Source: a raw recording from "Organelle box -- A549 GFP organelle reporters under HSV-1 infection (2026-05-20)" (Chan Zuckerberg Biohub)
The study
Live A549 human lung adenocarcinoma cells, each well carrying one GFP-tagged organelle marker, are left uninfected or given mCherry-tagged herpes simplex virus 1 (HSV-1) at MOI 3 and imaged by spinning-disk confocal every 3 h.

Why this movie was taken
It is one of 16 fields of infected well C3, part of a collection pairing organelle reporters with infection; uninfected fields with the same marker come from well D3. Nobody chose it for what it shows. Four panels show one field: top left, GFP-tagged COG8 (Golgi apparatus marker), maximum projection that may not span the cells' whole depth; top right, label-free phase reconstructed from brightfield, one plane; bottom left, the virus's mCherry, which fills infected cells, one plane; bottom right, Hoechst (DNA), one plane. There are 8 frames, at 0, 3, 6, 9, 12, 15, 18 and 21 h after virus was added; 0.349 µm per pixel. Cells can move, divide or detach unseen between frames. Fluorescence is reduced in size, with fixed contrast and gamma 0.7; the brightest parts can saturate. Bleaching, drift and focus are uncorrected. Fields of one well may overlap and are not independent replicates.

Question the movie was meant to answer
Over 21 h after virus is added, do the COG8 signal, viral mCherry, cell shape and nuclei change, and if so, when and in which cells?

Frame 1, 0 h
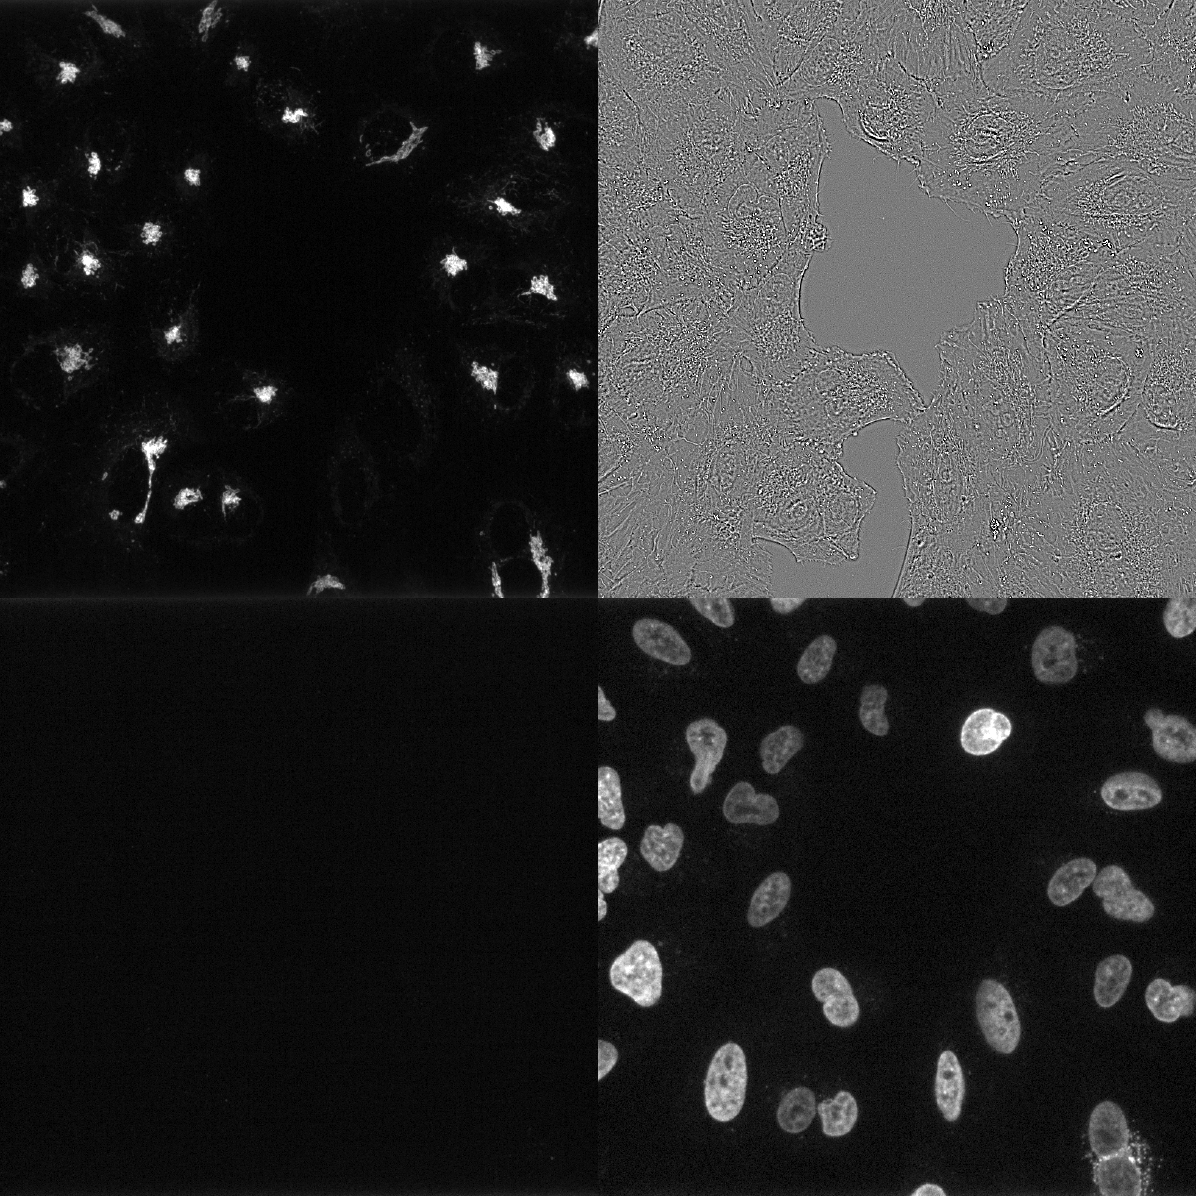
These A549 cells form a nearly closed epithelial sheet, and the experiment asks how HSV-1 will remodel them. COG8 belongs to the conserved oligomeric Golgi complex, which tethers vesicles recycling enzymes between cisternae and so maintains glycosylation. From other work, HSV-1 delivers its genome to the nucleus and replicates and packages DNA there; its glycoproteins mature through the Golgi, and capsids gain their final envelope from trans-Golgi or endosomal membranes. The Golgi is therefore both a viral resource and a likely casualty, while mCherry reports viral gene expression.

At 0 h the cells look uninfected. Most hold COG8 in one compact cluster beside the nucleus, as expected when microtubule motors gather Golgi stacks near the centrosome. Others stretch it into ribbons along the nuclear edge, and a few show only faint signal, probably low reporter expression. No cell shows mCherry above background, so expression has not begun detectably; virus may already be bound or entering. The cells are flat and well spread, with broad margins around a cell-free gap. Nuclei are mostly oval, some lobed, with textured chromatin and dark areas that are probably nucleoli. One is unusually bright and compact, and Hoechst-positive specks surround a touching pair: variation that precedes any visible infection.

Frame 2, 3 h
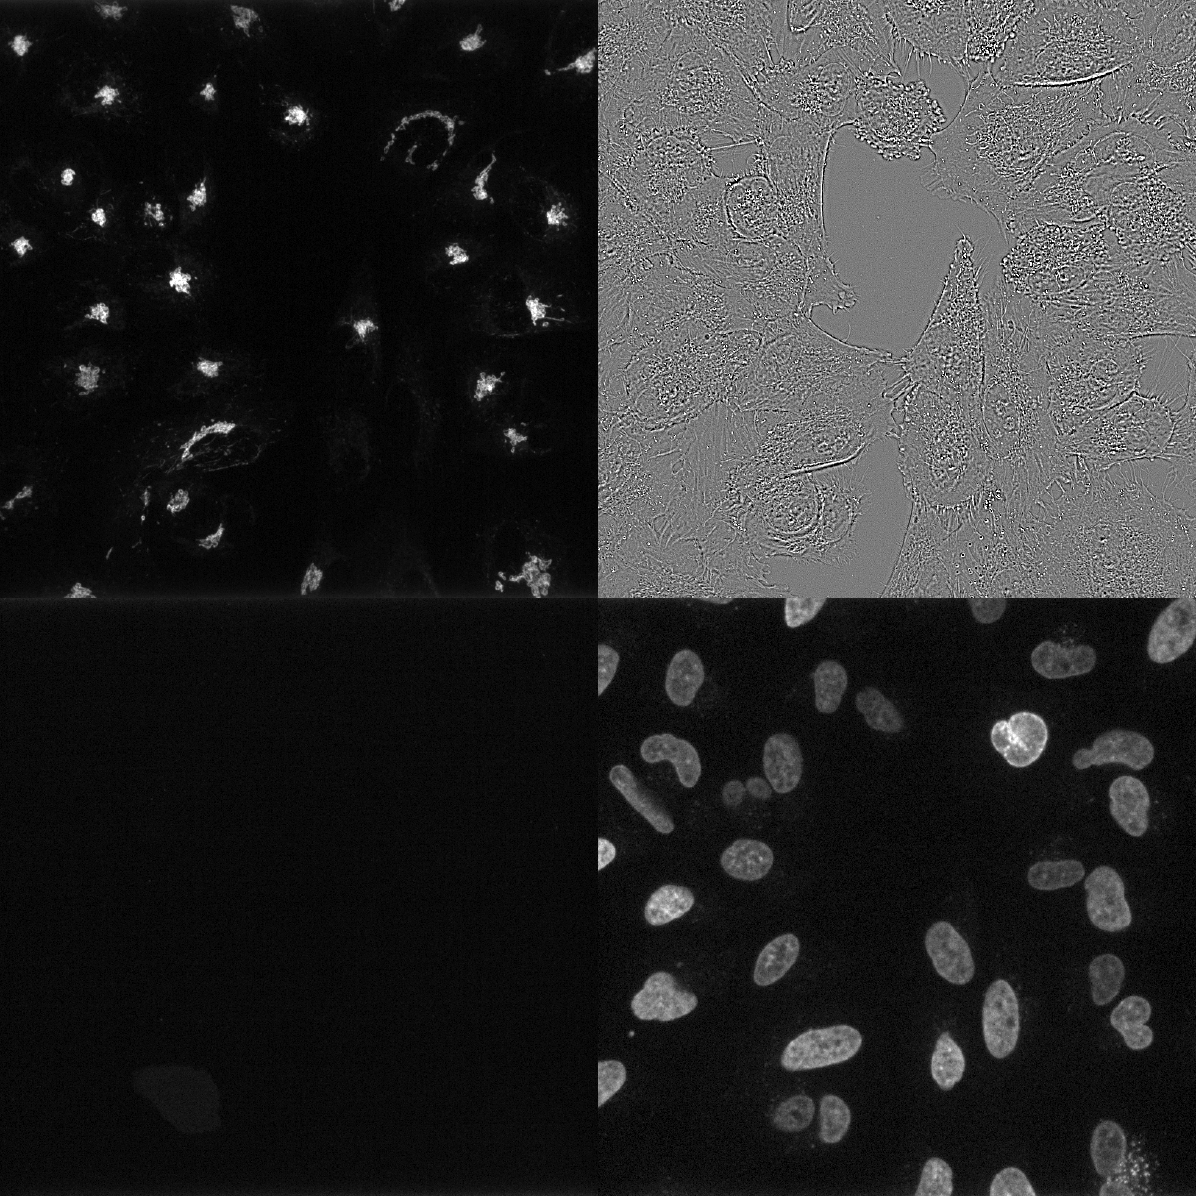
The first cell has begun clearly detectable viral expression: faint mCherry now fills one cell near the lower gap, outlining its body and stopping beside the second of two paired nuclei. This suggests that the virus has entered, delivered its genome and started expression there. The other cells may be uninfected or below detection; differences in virus dose and in when entry occurred could explain the lead. This cell's Golgi and nucleus are not clearly altered, so expression precedes obvious COG8 remodelling here.

The order may differ elsewhere. Left of the gap, one cell has rounded up over two small nuclei or nuclear lobes, and its compact COG8 has loosened into puncta while its mCherry is at most marginally above background. Early infection, stress or a recent division could each explain it.

The epithelium is still motile. A tapered cell reaches into the gap with its COG8 cluster ahead of its nucleus, a polarity common in migrating cells. Two cells bordering the gap look more contracted and granular, without mCherry, so contraction cannot yet be attributed to infection. The cell with the unusually bright nucleus has exchanged its one-sided Golgi ribbon for a broken arc around a now more deeply cleft nucleus, also without mCherry. Most other Golgi remain compact.

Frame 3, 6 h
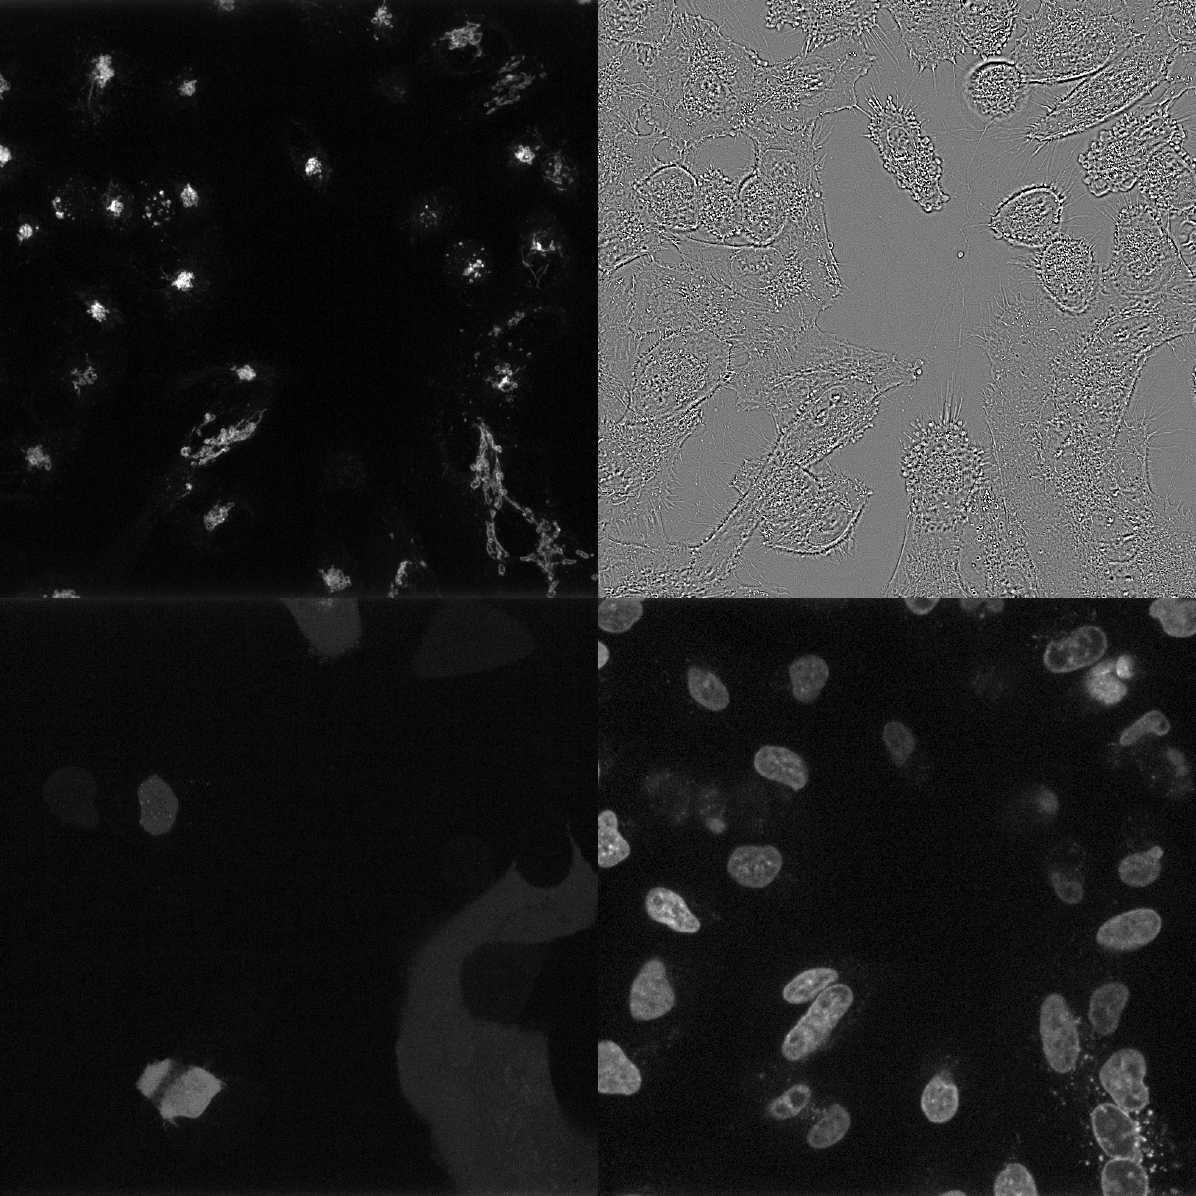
Infection is now detectable in a patchy minority of the cells, about a fifth of the field's area, and its damage shows. The first mCherry cell is brighter, probably from continuing viral expression; a neighbour's process crosses it as the unlabelled band. Its nucleus now has large Hoechst-poor hollows, and an infected cell at the upper edge has a chromatin rim. Both fit viral replication compartments displacing host chromatin, though neither proves it.

At the lower right, uniform mCherry spans about five nuclei and bypasses one cell that is much dimmer but already just above background, while COG8 runs in long looping strands among the nuclei. This suggests that cells have fused and mixed cytoplasm, as HSV-1 fusion glycoproteins can cause; adjacent cells expressing similarly remain possible.

The rounded cell at the left, whose COG8 was already loosening at 3 h, is now mCherry-positive with its COG8 scattered into puncta, consistent with Golgi fragmentation. However, contracted cells beside the gap also show dispersed COG8 with little or no mCherry, so rounding, undetected infection or stress could contribute. The gap has roughly doubled since 3 h as cells withdrew, whereas gaps in two uninfected fields were closing. Many mCherry-negative cells keep compact Golgi.

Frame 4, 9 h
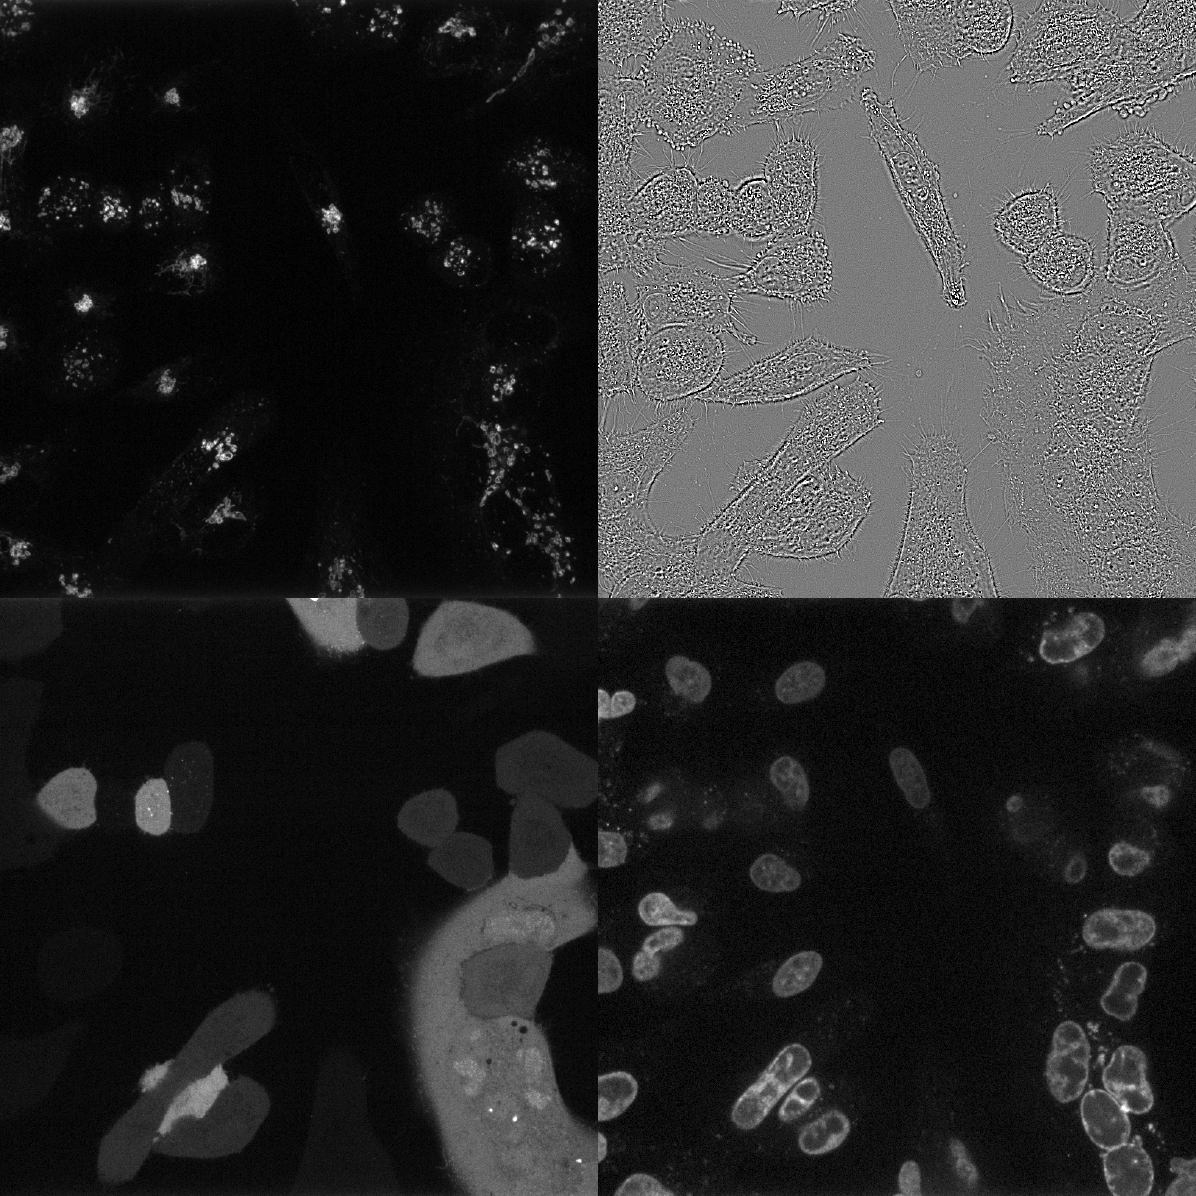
Infection is now spreading through the field in staggered steps. The cells that led at 6 h are much brighter, while many neighbours have just become detectably mCherry-positive. At MOI 3 this could reflect slower primary infections as well as early cell-to-cell spread; in fibroblasts at a similar MOI, onset and level of viral expression vary widely between cells (PMC6570482).

The contracted pair beside the gap, which had dispersed COG8 at 6 h, now clearly expresses mCherry, so undetected infection becomes the likelier explanation for that dispersal. COG8 is also scattered in a faintly positive rounded cell at the left, whereas the mCherry-negative spindle cell in the gap keeps it compact. At the lower edge of the gap, a contracted, mCherry-negative cell has disappeared as a separate body, and a faintly positive wedge occupies its place; it may have detached, been overgrown or merged.

The large lower-right territory brightened evenly around its nuclei, strengthening the case for a syncytium. The bypassed cell has brightened too but stays dimmer and sharply bounded, so its cytoplasm has not mixed. In the territory, COG8 strands have broken into rings and puncta, nuclei show chromatin rims and hollows, and mCherry is enriched in several nuclei, probably through nuclear retention. The spindle cell crossing the first infected cell shows similar Golgi and chromatin changes with only dim mCherry.

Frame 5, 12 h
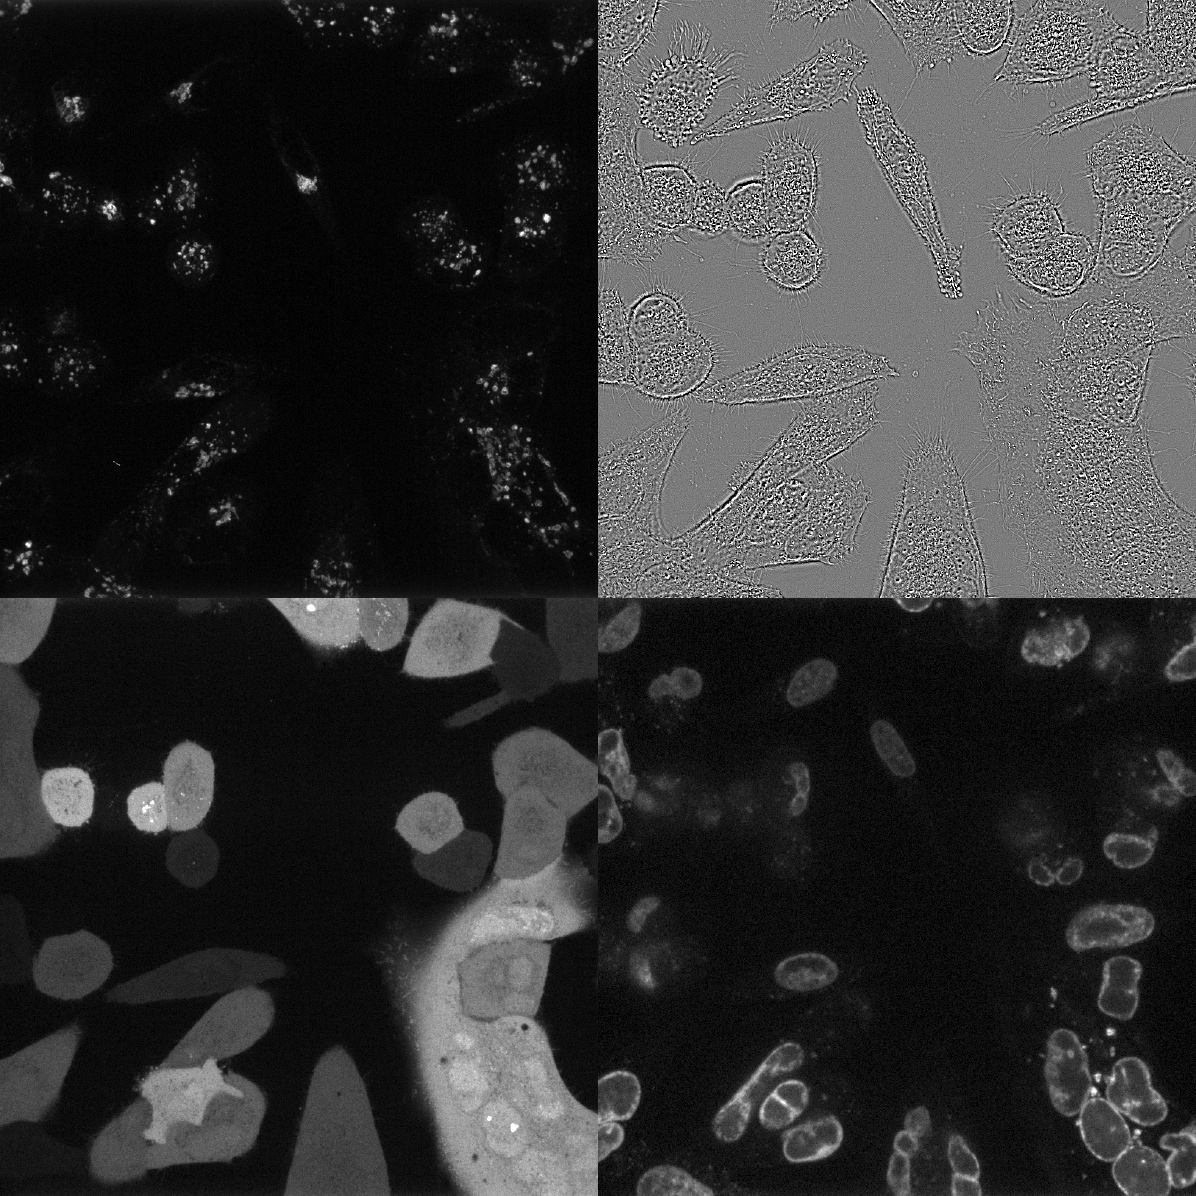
Infection is now detectable in most cells, about four in five of the nuclei in focus, and Golgi dispersal follows it. Near the left edge of the gap, a cell that was spread with long processes has rounded up, scattered its loosely clustered COG8 into puncta and begun faint mCherry expression, all within one interval, so the order is unresolved. The spindle cell crossing the first infected cell has brightened and its Golgi has broken up further, supporting infection as the cause.

Rounding is not essential: the flat syncytium has reduced its COG8 rings and strands to finer puncta. Its bypassed neighbour remains sharply bounded despite brighter mCherry, so infection alone does not ensure fusion. The wedge at the lower edge holds several rimmed nuclei within one even mCherry signal, suggesting a second syncytium, though adjoining cells expressing alike could look the same. The first infected cell's nucleus now has two large Hoechst-poor compartments divided by a chromatin bar, consistent with enlarging replication compartments.

At least three mCherry-negative cells keep compact COG8: the gap's spindle cell, whose nucleus is also even, and two at the upper left. One of the latter has contracted onto retraction fibres, possibly before detectable expression.

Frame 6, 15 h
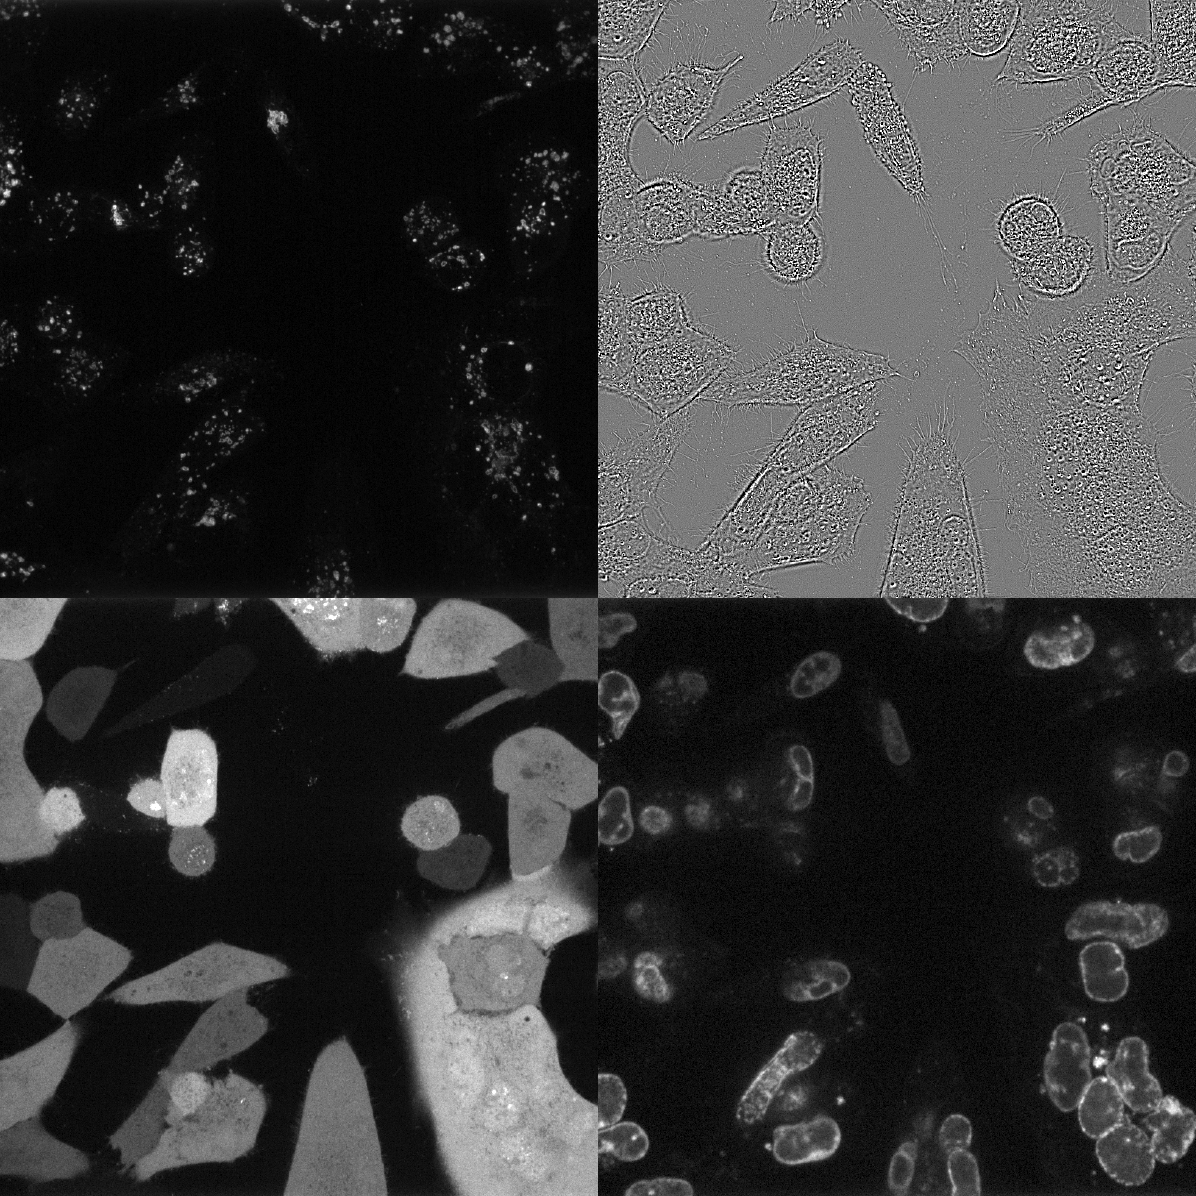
Infection is now recruiting the last holdouts while the earliest cells decline. At the upper left, the contracted, mCherry-negative cell has respread, turned faintly mCherry-positive and scattered its compact COG8, so its contraction was a reversible episode, with undetected infection still possible; the spindle cell beside it has also begun faint expression. A rounded positive cell at the left also respread as it brightened, showing that rounding is not necessarily terminal.

The spindle-shaped cell just above the first infected cell had dim mCherry and only a thin chromatin rim at 12 h; it is now brighter, with large Hoechst-poor hollows, consistent with replication compartments expanding within about three hours. The first infected cell has pulled in its arms to a small round body and its nucleus has left focus, probably because it is lifting off or dying.

The syncytium's nuclei have drawn closer together, but its bypassed neighbour remains unfused. The gap's cell, still without diffuse mCherry, continues to migrate: it retracts its tail onto fibres, and its intact Golgi has shifted to the opposite side of the nucleus, away from that tail. It now carries its first cluster of mCherry puncta, perhaps bound or engulfed material from infected neighbours.

